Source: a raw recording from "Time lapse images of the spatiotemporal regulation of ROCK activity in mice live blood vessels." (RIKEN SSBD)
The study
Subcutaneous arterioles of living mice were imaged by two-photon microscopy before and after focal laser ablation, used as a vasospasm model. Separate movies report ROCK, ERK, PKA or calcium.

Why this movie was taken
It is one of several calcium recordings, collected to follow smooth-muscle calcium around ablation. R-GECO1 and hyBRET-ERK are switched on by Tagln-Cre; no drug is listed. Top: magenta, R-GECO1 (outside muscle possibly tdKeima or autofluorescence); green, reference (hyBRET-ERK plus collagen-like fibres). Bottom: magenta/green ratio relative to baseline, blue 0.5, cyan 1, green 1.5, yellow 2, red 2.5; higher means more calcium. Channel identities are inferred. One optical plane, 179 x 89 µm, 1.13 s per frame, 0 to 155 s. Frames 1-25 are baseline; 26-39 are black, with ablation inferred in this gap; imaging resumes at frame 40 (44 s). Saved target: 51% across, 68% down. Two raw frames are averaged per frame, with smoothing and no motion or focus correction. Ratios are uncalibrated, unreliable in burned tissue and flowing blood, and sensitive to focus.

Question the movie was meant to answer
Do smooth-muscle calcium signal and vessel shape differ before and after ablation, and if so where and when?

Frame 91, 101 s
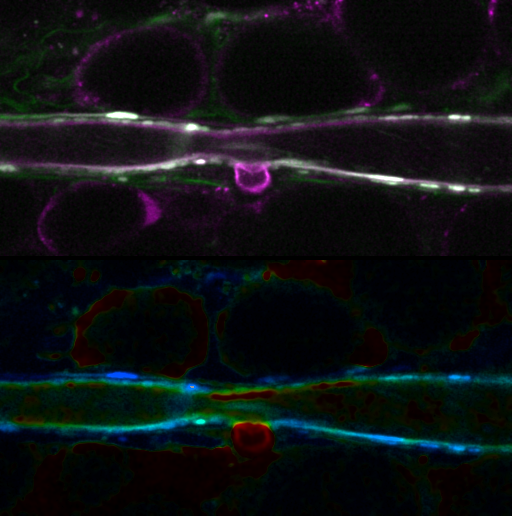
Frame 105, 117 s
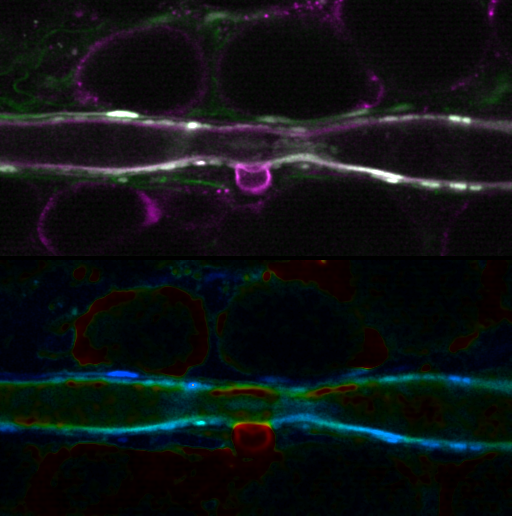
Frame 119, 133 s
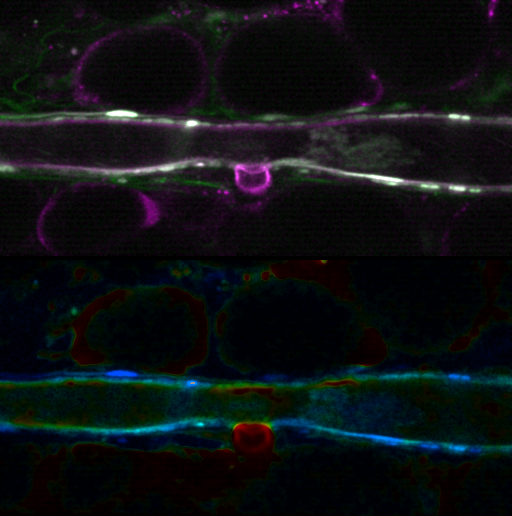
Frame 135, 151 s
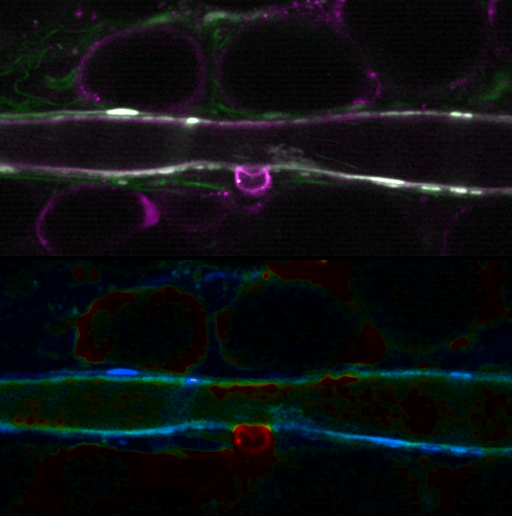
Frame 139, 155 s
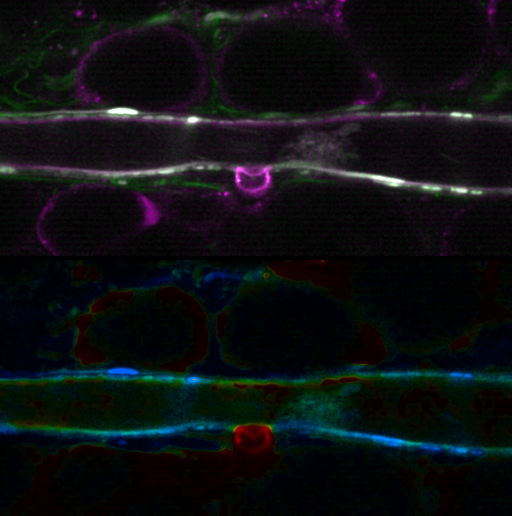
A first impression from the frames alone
A granular, probably platelet, plug grows, spans the lumen, is shed and regrows, and the second cycle is much shorter than the first. Frames: granules collect from about 109 s and span the lumen at 116-117 s. They spread into a lobed mass, streak away at 134 s, regrow from knobs, span again at 139-140 s and leave by 144 s. A third mass is rising at 155 s. The first mass stayed about 25 s and the second about 8 s. Established: platelet thrombi at injured walls can embolize and rebuild under flow. Inference: the lining becomes primed, or the reopened faster-flowing vessel strips loosely bound platelets before they consolidate. This could make the wound a repeating source of emboli. There are only two complete cycles, in one plane.

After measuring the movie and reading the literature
A clot repeatedly plugs and leaves a wound
After a laser burn in a small mouse artery, a grainy clump that is probably platelets twice grew across the channel beside the wound and washed away, then began a third time; the second round was shorter than the first, but the third was not, so there is no trend.

Identity and cause are untested: nothing labels platelets, there is one plane, and the movie stops during the third cycle. What is seen is two complete cycles and one unfinished, in one vessel of four movies.

A granular mass gathers on the lining just beyond the wound from 109 s, reaches the opposite wall at 116-117 s, becomes lobed, streaks away at 134 s and is gone one frame later. Knobs left at the site grow into a second mass that spans at 138-139 s and leaves by 144 s; a third nearly spans as the movie ends. Its area rises from under 5 to over 400 µm2, falls to 34, climbs to 228, falls to 8 and reaches 244. Stays of about 25 s and 8-9 s are right.

The trend is not. The third mass takes 9-10 s to span, against about 7 and 3 s, and has already outlasted the second cycle. Nor was the 109 s mass the first: a clump with beads washed out at 80-81 s and small clumps came and went until about 102 s. Priming or faster-flow stripping is unsupported; irregular breakage fits as well.

Could processing have made it? Averaging two raw frames, smoothing and contrast can blur a moving mass (the streaks of frame 120 and its inflated area) and limit timing to about 1 s. They cannot create growth from the wall over many frames and abrupt loss. A single plane could hide residue or an open channel.

In 2 of 2 complete cycles the vessel narrowed at and beyond the plug after first contact (18.3 to 11.8 µm, then 19.1 to 15.6, close by) while upstream width held. Static tissue barely moved and the wall ratio did not rise beyond noise. A pressure drop beyond a near-occlusive plug is my inference. Against it, width recovered while the mass still spanned, a third dip came when the second mass left, none came when the first left, and the third near-spanning gave little. Calcium-independent constriction remains open.

Three sister movies showed nothing comparable in sampled frames, weak evidence because much of each is in spasm. Repeated formation and shedding of platelet plugs at a damaged narrowing is established, as Folts cyclic flow reduction, and repeated detachment has been imaged in injured mouse arteries. No source paper was found. What is left as new is the setting and the brief narrowing in two events. Labelled platelets, volumes and downstream flow would settle it.

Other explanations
1. One persistent clot entering and leaving the plane: about 0.08. For: single plane. Against: the mass is displaced and streaks downstream (frame 120), static tissue hardly moves, and regrowth starts from small wall knobs. Hidden residue is possible.
2. Aggregated red cells or leukocytes rather than platelets: about 0.12. For: no marker. Against: fine granular wall-attached growth with blood streaks around or beyond it.
3. Reporter-positive wall debris for the late masses: about 0.05. For: bright beads are shed at frames 58-73. Against: late masses are dim and grow again.
4. Active constriction by released thromboxane or serotonin causing the dips: about 0.25. For: calcium-independent contraction not excluded, and the dips do not simply follow spanning. Against: recovery in about 4 s, no ratio rise.
5. Tissue motion or focus causing the dips: about 0.1. For: a small sideways shift of static tissue at the same frames. Against: far too small, and upstream width is unchanged.
6. Irregular breakage, so that the shorter second cycle is chance: about 0.85; 2 cycles plus a slower third.

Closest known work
Nearest opened: PMC3096575 (passages), Folts model in dogs: platelet thrombi periodically form at a damaged stenosis and embolise distally, seen as cyclic flow reductions. Same: damage, narrowing, repeated form-and-shed. Differs: large coronary artery, mechanical cylinder, flow probe rather than images.
PMC13375435 (opened): describes the same cycle, a plug repeatedly forming and fragmenting over a stenosis; a clinical case whose references include vasoconstriction during cyclic flow variations.
PMC5576334 (opened): injured mouse carotid; about 7 large thrombi wash away per mutant mouse in 10 min, none in most wild types; repeated detachment in mice given mutant platelets. Differs: mutant integrin, large artery, marked platelets.
PMC8445961 (opened): its references list Van Gestel 2007 on ADP, thrombin and arteriolar thrombus embolization after micropuncture; not opened, but closest by title.
PMC3788741 (opened): platelets on laser-injured mouse arterioles; the passages read do not report shedding cycles.
Left as new: only the setting (skin arteriole, no platelet label, cycles of seconds) and the brief downstream narrowing, seen in 2 of 2 cycles of one vessel.

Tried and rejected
Peak-to-peak diameter at fixed columns failed where the plug was the brightest feature; replaced by tracked walls. First area mask carried wall glow of about 80-100 µm2; replaced by wall-aligned subtraction. Streak angle as a flow proxy: no clear change, sensitivity untested. Lumen speckle upstream: uninformative. Automatic tests in other movies were swamped by changing spasm or wrong wall peaks and are not used as evidence of absence. A simple rule that width follows plug spanning was tested in a check and failed: it holds at first contact (2 of 2) but not for the rest of the span or at shedding.

